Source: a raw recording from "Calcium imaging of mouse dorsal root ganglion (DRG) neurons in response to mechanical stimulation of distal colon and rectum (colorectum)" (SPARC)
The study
The authors image dorsal root ganglia (DRG) still connected to the mouse colorectum ex vivo, and study how colorectal afferents respond to mechanical stimuli and to chemicals (acidic hypertonic solution, inflammatory soup), and where these neurons lie.

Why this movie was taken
It is one of many recordings, made ganglion by ganglion and stimulus by stimulus. This is the L5 DRG of a male, 25.8 weeks, saline group. VGLUT2 sensory neurons express GCaMP6f (brighter when calcium rises); widefield. The file name suggests graded colorectal distension (15 to 60 mmHg), but this is not certain; onset times are not recorded. Only a small share of the neurons serve the colon. Top: fluorescence as deposited, reduced in size. Bottom: same field, aligned, showing each spot's rise over its baseline relative to its surroundings (black none, white 4%), lightly smoothed; it hides field-wide changes, and movement, focus shifts or debris can light it up. Rings or crescents there are probably dust. 175 frames, one in 12 kept, over about 35 s (timed from this mouse's other recordings), so brief events can be missed. Scale not recorded. The recording was not chosen for its content and may be uneventful.

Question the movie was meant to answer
Do any neurons in this ganglion change their calcium signal during the recording, and if so which and when?

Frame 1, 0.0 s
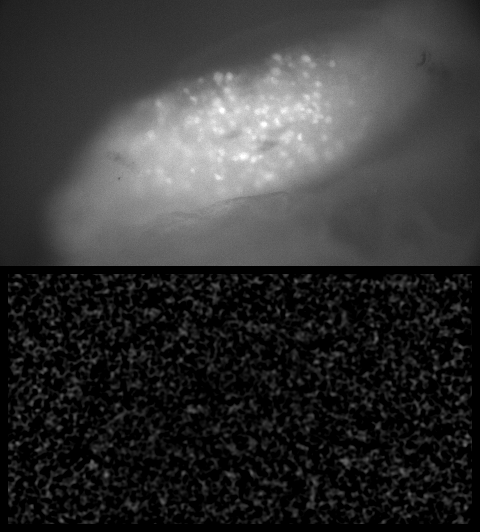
The L5 dorsal root ganglion holds the cell bodies of sensory neurons, each sending one axon branch to the periphery and another toward the spinal cord. Here some of those peripheral branches still reach the colorectum. If the gut wall is stretched, mechanosensitive endings should depolarise and fire. In sensory neurons generally, spikes that invade the soma open voltage-gated calcium channels, and the calcium they admit makes GCaMP6f brighten quickly and then fade over roughly a second or so as the cell clears it. The reporter therefore indicates somatic calcium, an indirect sign of firing. Few L5 neurons serve the colon: in a similar mouse preparation only 7 of 791 responding colorectal afferents lay in L5, all of them high-threshold muscular afferents (PMC6513768). A distension response would therefore probably involve only scattered cells, and even a strong stimulus could leave this ganglion silent.

At the start, the ganglion appears to be at rest. Many round VGLUT2 somata stand out in its middle and along one margin, while the paler tapering ends probably carry mostly axons or cells out of focus. A bright soma is not necessarily an active one: reporter expression, resting calcium and depth all set its baseline. The map of rises over baseline shows noise-like texture across tissue and bath alike, and a faint flattened streak in the mid-ganglion that is too thin to be a soma, so no neuron is convincingly active yet.

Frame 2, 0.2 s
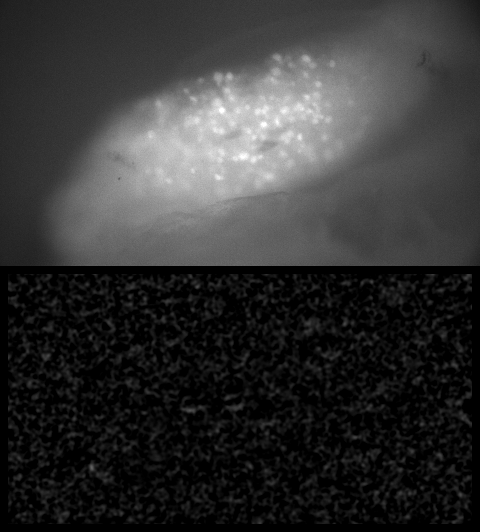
The neurons still appear to be at rest. Over these 0.2 s no soma shows a calcium rise that stands clear of the noise, and the same VGLUT2 cell bodies keep their relative brightness. GCaMP6f would begin to brighten within about this time if a soma fired a strong burst, so the flat signal argues against vigorous firing in the visible cells. It cannot exclude single spikes, which may admit too little calcium to detect here, or activity in deeper, blurred cells.

Two faint, flattened streaks in the mid-ganglion, one beside a dark patch on the tissue, now stand out more clearly because the noise is lower; they were already faintly present at the start. They are thin, slightly curved crescents rather than filled, soma-shaped signals, so dust in the light path or a slight offset of the tissue is a likelier cause than calcium entry. A weak spot in the pale tapering end was also present at the start and matches no distinct cell body, so I would not count it as a responding neuron.

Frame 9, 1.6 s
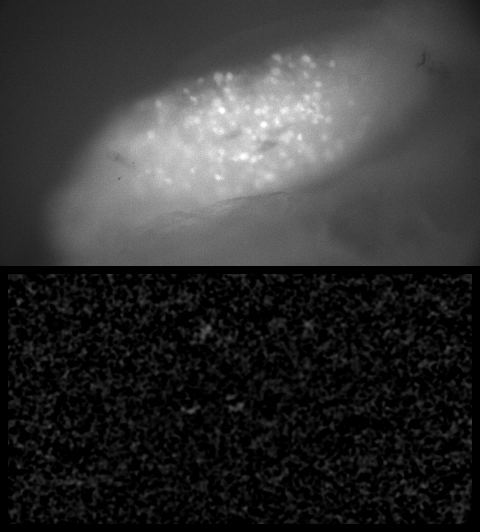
The neurons still show no convincing activity. Over these 1.4 s, no VGLUT2 soma develops the quick rise and slower decay expected after a burst of spikes, so calcium entry and clearance in the visible cells probably remain near resting balance. If distension has already begun, it has not recruited any of them detectably; if it has not, this is simply baseline.

A faint, irregular patch appears only at 1.6 s, near a pair of bright somata at the upper margin but apparently just beyond the ganglion's edge. It matches no distinct cell body, so it is not a neuronal response unless it grows into a soma-shaped signal. A weaker spot near a bright marginal soma farther along the same edge barely exceeds the noise and was faintly present earlier.

The two mid-ganglion crescents persist without a transient's decay while the ganglion holds still, further favouring fixed dust over calcium. The weak spot in the tapering end has faded, which supports leaving it uncounted.

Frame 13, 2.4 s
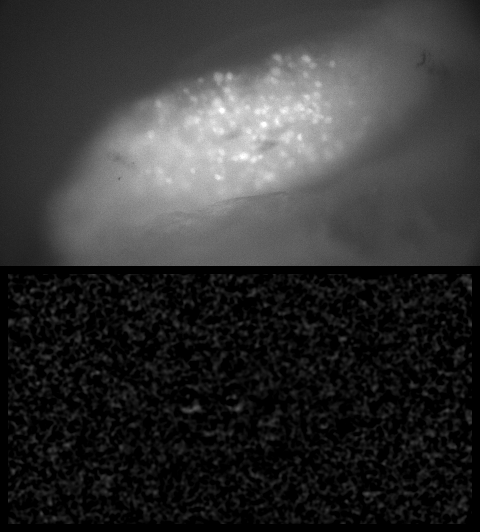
The visible neurons still appear to be at rest, with no soma showing a calcium transient that lasts. The patch just outside the upper margin became brighter and more compact by 1.8 s, about 4% above its local baseline, moved toward the ganglion's edge, had shrunk by 2.0 s and was lost by 2.2 s. At 2.4 s a compact spot about 4% darker than baseline lies just inside that margin, farther along the same path.

A soma stays in place, and after a burst GCaMP6f usually fades over several tenths of a second or longer, as calcium is pumped out or sequestered and then unbinds from the reporter. A signal that travels, and turns from bright over the bath to dark over the tissue, is what a drifting particle would give: it scatters light against the dark bath but blocks some of the fluorescence of the ganglion beneath it. Somatic calcium in a marginal cell cannot do this.

The weaker spot farther along that edge has also gone. The two mid-ganglion crescents persist without decaying, so they remain poor candidates for neuronal firing. Any distension under way has not yet recruited a detectable cell.

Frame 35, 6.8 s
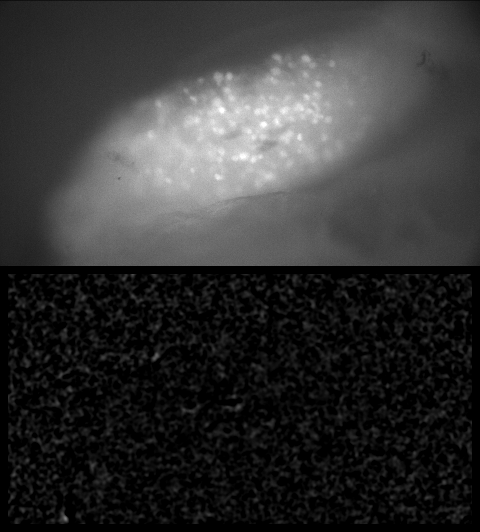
The visible neurons remain at rest over these 4.4 s: no VGLUT2 soma brightens and then decays as it should after a burst. Somatic calcium probably stays near its resting balance, so any distension under way has still not recruited a detectable cell.

The clearest change is a fall, not a rise. The dark spot that entered at the upper margin travels across the ganglion toward the pale tapering end, reaching it by about 5 s and continuing to its far edge by 6.6 s, and dims each place it crosses by about 3% for a few tenths of a second. A second dark spot crosses the mid-ganglion between about 3.2 and 4.2 s. A neuron cannot pass its calcium along like this, so these are particles drifting over the tissue.

Two small bright spots end the interval. One, at the upper margin from 6.6 s, lies next to a lone marginal soma but apparently just beyond it, and is probably another particle; it would become a candidate only if it persisted on the soma. The other, at the edge of the tapering end at 6.8 s, lies where the first particle leaves the tissue for the bath. The two mid-ganglion crescents persist, too long for clearance after one burst. From about 5 s the ganglion also shifts very slightly, by about a twentieth of a soma's width.

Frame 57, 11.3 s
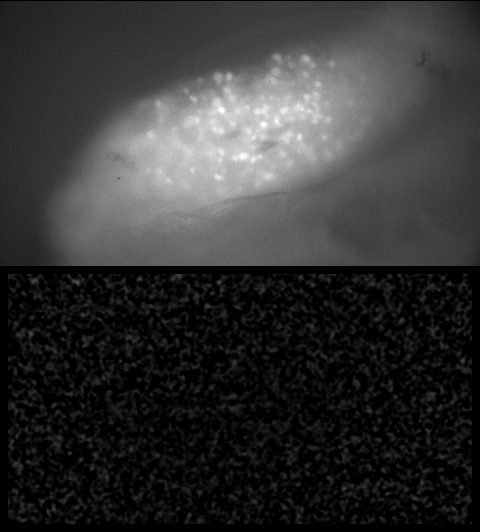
The visible neurons remain at rest through these 4.5 s: no VGLUT2 soma shows a rise that holds its place and then decays, so somatic calcium still appears to be near its resting level. The spot at the upper margin had gone by 7.6 s without settling on the neighbouring soma. The one at the edge of the tapering end, last seen at about 7.2 s, was the drifting particle passing into the bath. Neither therefore became a neuronal candidate, though a small, brief transient between sampled frames could be missed.

The ganglion itself moves slightly. It stays displaced by about a twentieth of a soma's width until about 9.5 s and returns by 9.7 s. The two mid-ganglion crescents weaken together toward 9.1 s, recover at 9.9 to 10.9 s and fade into the noise by 11.3 s, when the ganglion begins to shift again. Crescents that follow the tissue's position fit fixed dust better than coordinated firing. At 9.9 s a faint patch also appeared, for one frame only, near the dark smudge in the tapering end. The small shift lasted about as long as the 5 s pressure steps used in similar work (PMC6513768), so the gut may have been stretched, but one slight movement cannot date a stimulus.

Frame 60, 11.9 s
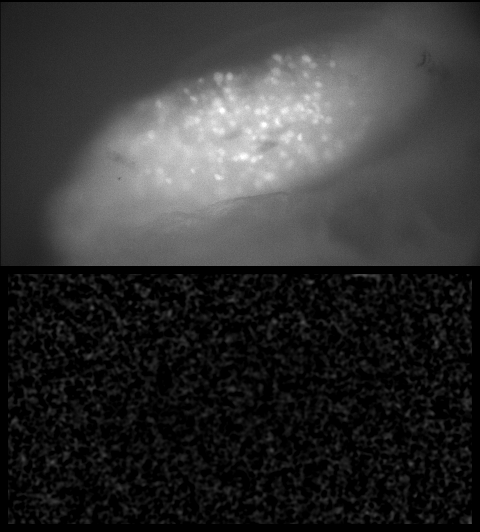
The ganglion shifts while its neurons stay at rest. Between 11.3 and 11.9 s it moves by about a fifth of a soma's width, several times more than before, and stays there. The deposited frames are stabilised, so the somata appear still, but the two mid-ganglion crescents vanish and a thin strip lights up at the border of the field, as expected if dust and field edge have shifted relative to the aligned tissue.

No VGLUT2 soma shows a calcium rise above the noise, and the cell bodies keep their relative brightness, so none appears to have fired a burst strong enough to load its soma with calcium. A small oval of lowered signal, seen only at 11.9 s, lies just inside the upper margin near an isolated bright soma. A resting neuron has little calcium to lose this abruptly, so a passing particle or the movement itself is likelier than a real fall in somatic calcium.

A pull through the attached nerve as the gut distends could move the ganglion like this, but a single shift does not show its cause. Weak firing or activity in deeper cells remains possible.

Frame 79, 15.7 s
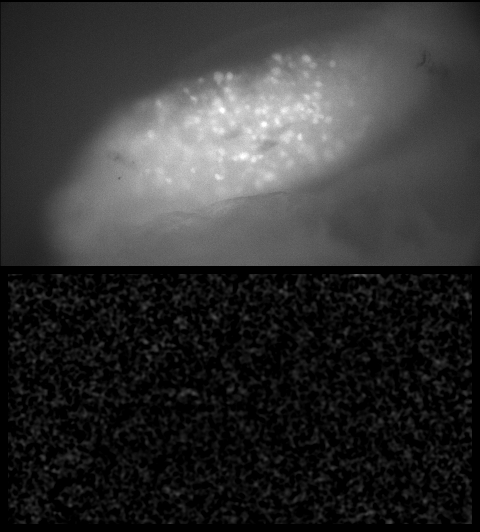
The visible neurons remain at rest over these 3.8 s. No VGLUT2 soma shows a calcium rise that holds its place and then decays, although the ganglion stays displaced by about a fifth of a soma's width throughout. If a stretch of the gut is holding it there, that stretch has not driven detectable somatic firing.

The nearest thing to an exception lies beside a cluster of moderately bright somata in the mid-ganglion. A faint, flattened patch is visible there at 13.1 s, sinks close to the noise from 13.7 to 15.1 s, and is slightly stronger at 15.7 s. Two weak bursts in one neuron could produce such a recurrence, but the patch is arched rather than soma-shaped, lowered signal lies next to it at 15.7 s, and it sits opposite the place where one of the earlier crescents lay. Together the two outline a ring wider than a typical resolved soma, so it is probably the other rim of the same dust, uncovered now that the ganglion has moved. It would become a candidate only if it filled a soma and then faded over several tenths of a second or longer. The earlier oval of lowered signal has gone.

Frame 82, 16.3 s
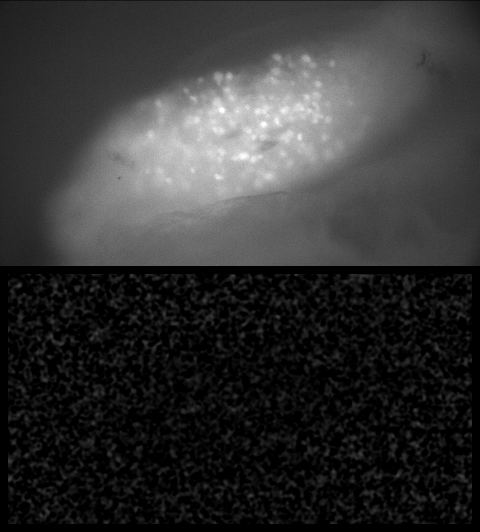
The ganglion springs back while its neurons stay at rest. Between 16.1 and 16.3 s it returns close to its earlier position, after about 4.9 s of displacement, and the strip at the field border weakens with it. No VGLUT2 soma develops a calcium rise that stands clear of the noise.

The arched patch beside the mid-ganglion cluster is weaker at 15.9 s and lost in the noise as the ganglion returns, without ever filling a soma. A weak calcium transient could sink into the noise this quickly, but its timing, tied to the movement, and its arched shape make fixed dust the better explanation, and I would not count it as a responding neuron.

The sudden shift, the hold of about 5 s and the sudden return resemble one of the 5 s pressure steps used in similar work (PMC6513768). A pull from a distended gut is therefore plausible, though not shown. At 16.3 s a faint patch in the bath beyond the upper margin, where there are no cell bodies, marks the level of fluctuation that a real response would have to exceed.

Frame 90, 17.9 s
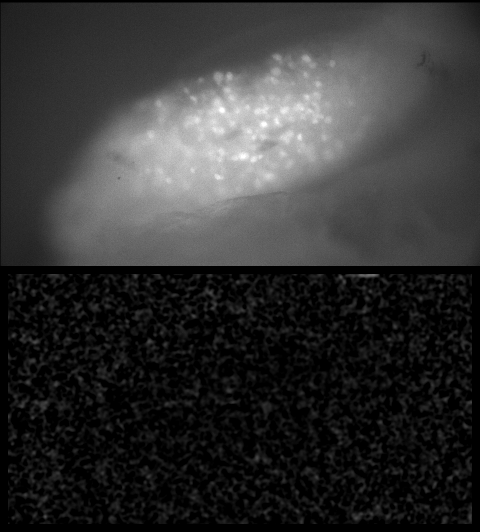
The ganglion shifts again, farther than before, while its neurons stay at rest. At 17.7 to 17.9 s it moves by between a fifth and a quarter of a soma's width, about 6.4 s after the previous shift began. No VGLUT2 soma gains a rise that fills the cell and then decays, so calcium entry probably still stays close to what the cells can clear.

The two mid-ganglion crescents return at 16.5 s, hold until 17.5 s and are nearly lost at 17.7 s, as the ganglion starts to move. Their timing alone could pass for a slow transient, but they have the same flattened shape and places as before and rise and fall together with the ganglion's position, which favours fixed dust over two neurons firing in step. The strongest rise, the thin strip at the very border of the field, brightens at 17.7 to 17.9 s beyond any cell bodies and is an edge effect of the same displacement.

A second, larger shift after a regular interval fits stepwise stretching of the gut, which would tug on the ganglion through its nerve, better than random vibration.

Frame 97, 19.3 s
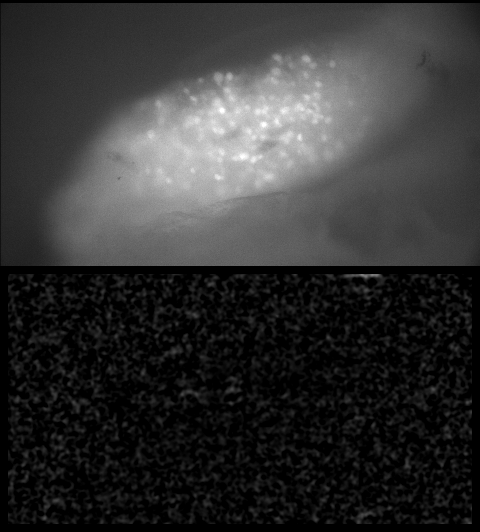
The visible neurons probably remain at rest over these 1.4 s, since no VGLUT2 soma shows a rise that fills the cell and then decays, although the ganglion is held about a quarter of a soma's width from its starting position.

The arched patch beside the mid-ganglion cluster of moderately bright somata, seen before at 13.1 and 15.7 s, returns at 18.1 to 18.3 s and is clear again at 19.1 to 19.3 s, when the displacement also grows slightly. A second small, curved patch strengthens near it from 18.9 s. Two afferents answering the same stretch could rise together, but GCaMP6f in a firing soma should brighten across the whole cell rather than along a thin arc. Both arcs lie opposite the crescents that show when the ganglion is back in place, so they are probably the other rims of the same fixed dust. The strip at the border of the field persists throughout, as the displacement does.

If this is a pressure step, a low- or high-threshold muscular afferent should be firing now. A soma-wide rise that outlasted the displacement would make a candidate; none is seen.

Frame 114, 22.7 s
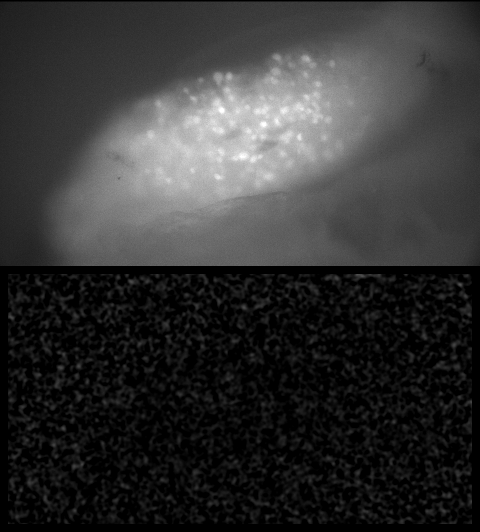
The visible neurons probably remain at rest over these 3.4 s: no VGLUT2 soma fills with signal and then decays, so any distension under way has still not raised somatic calcium detectably.

The ganglion stays displaced by about a quarter of a soma's width until 22.5 s and has sprung most of the way back by 22.7 s. The hold lasted about 4.9 s, as long as the previous one. The two curved patches beside the mid-ganglion cluster persist, with fluctuations, until 22.3 s, weaken at 22.5 s and are lost in the noise by 22.7 s, when the strip at the field border also weakens. After sustained firing, GCaMP6f could fade this fast, but calcium clearance in neurons would not dim a strip beyond the cell bodies at the same time.

From 20.5 to 22.3 s a faint, straight line crosses near the patches, more like a fixed camera pattern than anatomy. Line, arcs and strip share one cause: dust and camera pattern fixed in place, shifted relative to the aligned tissue. Neither patch counts as a responding neuron. Two holds of equal length, the second larger, fit rising pressure steps in the gut, although no pressure record confirms it.

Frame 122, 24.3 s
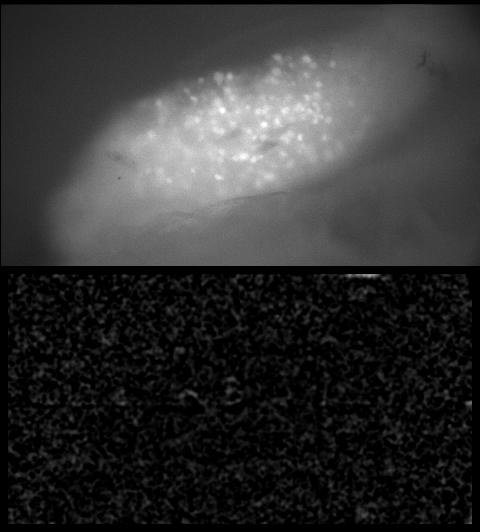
The ganglion makes its largest shift yet while its neurons stay at rest. At 24.3 s it moves by about a third of a soma's width, about 6.6 s after the previous shift began. Through 24.1 s no VGLUT2 soma rises above the noise, and at 24.3 s none fills with signal, so somatic calcium has still not risen detectably.

What returns at 24.3 s is the pair of curved patches beside the mid-ganglion cluster, together with faint straight lines across the tissue. The strip at the field border is just visible at 24.1 s and strong at 24.3 s. Neurons driven by a shared stimulus could light up together, but their calcium would not also brighten a border strip or straight lines. This joint appearance strengthens the reading that dust and camera pattern have shifted relative to the aligned tissue.

Bath flow or chance vibration would hardly move the ganglion abruptly, at nearly even intervals and farther each time. A graded distension protocol would, by pulling harder on the nerve at each step, so this movement probably marks the onset of a pressure step. A strong stretch should reach even high-threshold endings, yet no soma answers in this frame.

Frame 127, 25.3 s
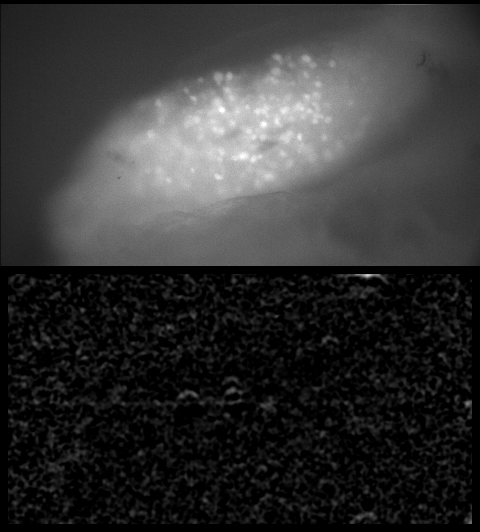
The visible neurons remain at rest over this second: no VGLUT2 soma fills with signal and then decays, although the ganglion is held about a third of a soma's width from its starting position, probably by a strong pressure step in the gut. In other preparations, slowly adapting gut afferents keep firing through a held stretch, which could hold GCaMP6f up this long, so the persistence of the curved patches beside the mid-ganglion cluster does not by itself rule out firing.

Their shape and company argue against it. They stay thin arcs, with lowered signal beneath the clearer one by 25.3 s. A third small arc, near the isolated somata at the upper margin, is clearest from 24.9 to 25.1 s, and a similar one sharpens beyond the ganglion, where no cell bodies are resolved. All bow the same way and accompany the straight line and border strip, as expected if fixed dust has shifted relative to the aligned tissue. Across the resolved somata, brightness relative to the surroundings does not step up with the shift, beyond the small change under the dust.

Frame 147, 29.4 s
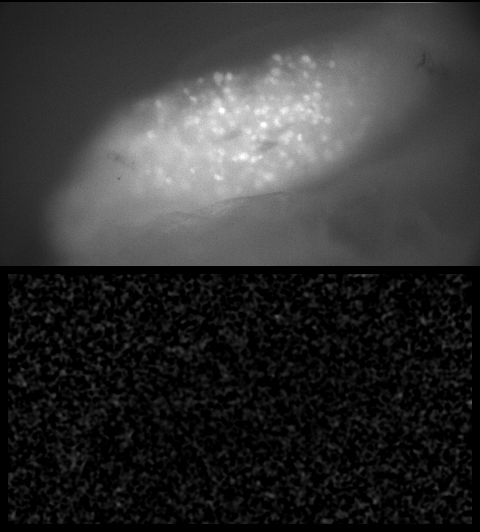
The visible neurons remain at rest over these 4.1 s. No VGLUT2 soma fills with signal and then decays, and the cell bodies keep their relative brightness.

The ganglion stays displaced until 29.2 s and has sprung most of the way back by 29.4 s, after about 5 s. The arcs beside the mid-ganglion cluster persist with no steady decline until 29.0 s, weaken at 29.2 s and are lost in the noise by 29.4 s. If afferents were adapting to a held stretch, their firing and calcium would be expected to decline at rates that differ from cell to cell. Instead the arcs disappear together with the straight line, and the border strip nearly vanishes too, which calcium clearance cannot explain. No arc counts as a responding neuron.

The ganglion has now made four shifts, beginning near 5, 11.3, 17.7 and 24.3 s, each larger than the last and each held for about 5 s. Similar work stretched the colorectum in four 5 s steps of 15, 30, 45 and 60 mmHg (PMC6513768). Another distension recording of this ganglion shows the same steps at the same times, and a shear recording does not. The gut was therefore very probably distended, and the visible neurons did not answer.

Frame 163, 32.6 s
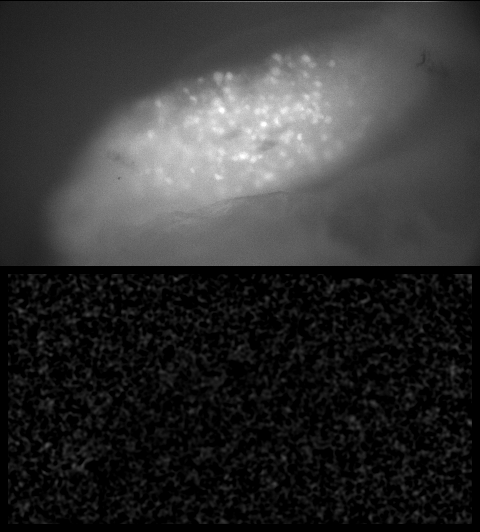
The visible neurons remain at rest over these 3.2 s: no VGLUT2 soma fills with signal and then decays. The ganglion stays close to its starting position, so the gut has probably been released, and no cell fires an after-response that can be detected.

The most persistent change is a weak, irregular patch in the pale tapering end, where no cell body is resolved. It was already faintly present from 28.8 to 29.2 s, before the ganglion sprang back, becomes distinct by 30.4 s, is clearest near 31.6 s, and is more diffuse by 32.6 s. A deep afferent could stay bright this long, but one driven by stretch should fade once the stretch ends, and scattering should make it a smooth, stationary glow. This patch keeps changing shape beside an area of lowered signal. Parts of the same region have also been brightening slowly, by at most about 1%, since the recording began. Slow drift of the tissue or of focus explains this better than firing, so I would not count it as a neuron.

Near the somata at the upper margin, faint flecks at 31.6 s barely exceed the noise and fade by 32.6 s. The mid-ganglion arcs have not returned, which agrees with the ganglion staying in place.

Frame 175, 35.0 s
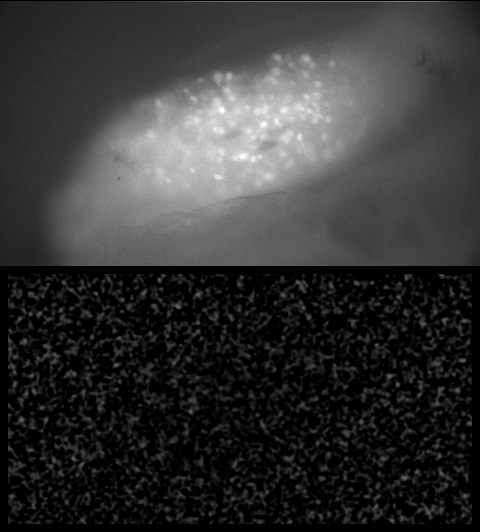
The visible neurons remain at rest to the end: no VGLUT2 soma fills with signal and then decays. The weak patch in the pale tapering end stays in roughly the same place and is clearest again from 34.2 to 34.6 s. That makes drifting particles less likely, but a signal that lasts over 5 s beyond the last shift of the ganglion does not follow the probable stretch either. Its ragged shape and the absence of a resolved soma favour slow movement or a focus change; activity in a deep afferent remains a remote possibility.

A tiny fleck near somata toward the upper margin appears only at 34.6 s, too briefly to count. At 35.0 s the noise in the map rises across tissue and bath alike, as at the start, so the loss of both signals there cannot be read as calcium clearance.

Over the whole recording, then, no neuron convincingly changed its calcium, although the ganglion's stepwise shifts make it very probable that the gut was distended. The simplest reason is anatomical: colonic afferents are rare in L5 (under 1% of those found in similar work, PMC6513768) and may be absent from this focal plane. They could also be too deep, or firing too weakly, to show.

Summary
Sensory neurons in the L5 ganglion carry signals from the periphery, a few of them from the colorectum. When stretch makes such a neuron fire, spikes reaching the soma should open calcium channels, and GCaMP6f should brighten across the cell and then fade as calcium is cleared. Over 35 s no resolved VGLUT2 soma did this: the cell bodies kept their relative brightness from 0.0 to 35.0 s. The ganglion did move, in four steps of growing size: a very slight shift from about 5 to 9.5 s, then about a fifth, a quarter and a third of a soma's width at 11.3–16.2, 17.7–22.5 and 24.3–29.2 s. Each lasted about 5 s. Similar work stretched the colorectum in four 5 s steps from 15 to 60 mmHg (PMC6513768), so these shifts very probably mark the distension steps. Thin crescents and arcs in the mid-ganglion, and a border strip, changed with the shifts; they are opposite rims of fixed dust, and field-edge effects. The spots at 1.6–2.0 s and at the tapering edge at 6.8 s were one particle that drifted across the ganglion, bright over bath and dark over tissue. A weak, ragged patch in the pale tapering end, from about 28.8 to 34.6 s, is probably slow drift.

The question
No neuron convincingly changed its calcium signal, so there is no responder to name or time. For resolved somata the answer is a fairly clear no: modelled rises of 3% that fade over about a second would have been seen in most of the roughly 110 somata, but rises of 2% in only about half. In another distension recording of this ganglion, one small, cell-sized spot filled with signal, about 10% above its surroundings, faded, partly recovered and faded again, so a filled response can be seen in such a recording. Single spikes, very brief transients between kept frames, deep cells and changes shared by the whole field could still be missed. Pressure was not recorded, but the likely steps are known from the movement, and no soma brightened in time with them beyond the change seen in other tissue.

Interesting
1. The ganglion probably reports the stimulus by moving. A second distension recording of the same ganglion shows the same four growing steps at the same times, and a shear recording does not, so vibration or bath flow is unlikely. A pull through the attached nerve is the likeliest cause; spontaneous gut contraction would not keep such timing. I am confident of the movement and fairly confident of the stretch. Recording gut pressure with the video, or repeating with the nerve cut, would test this.

2. The neurons stayed silent during probable distension up to noxious pressure. Colonic afferents are rare in L5: 7 of 791 in similar work, all high-threshold muscular (PMC6513768). Their absence from this focal plane is the simplest reading; weak or deep responses are alternatives. Imaging several depths, and L6 with the same steps, would separate these. Nerve stimulation or high potassium would show whether these somata can respond.

3. The patch in the tapering end lay where no soma is resolved, appeared before the last step ended and outlasted it by about 5 s. Parts of the same area had brightened slowly since the start. Drift or focus change is likelier than a deep active neuron; my confidence is moderate. Confocal or two-photon imaging at that depth with repeated stimuli would help.

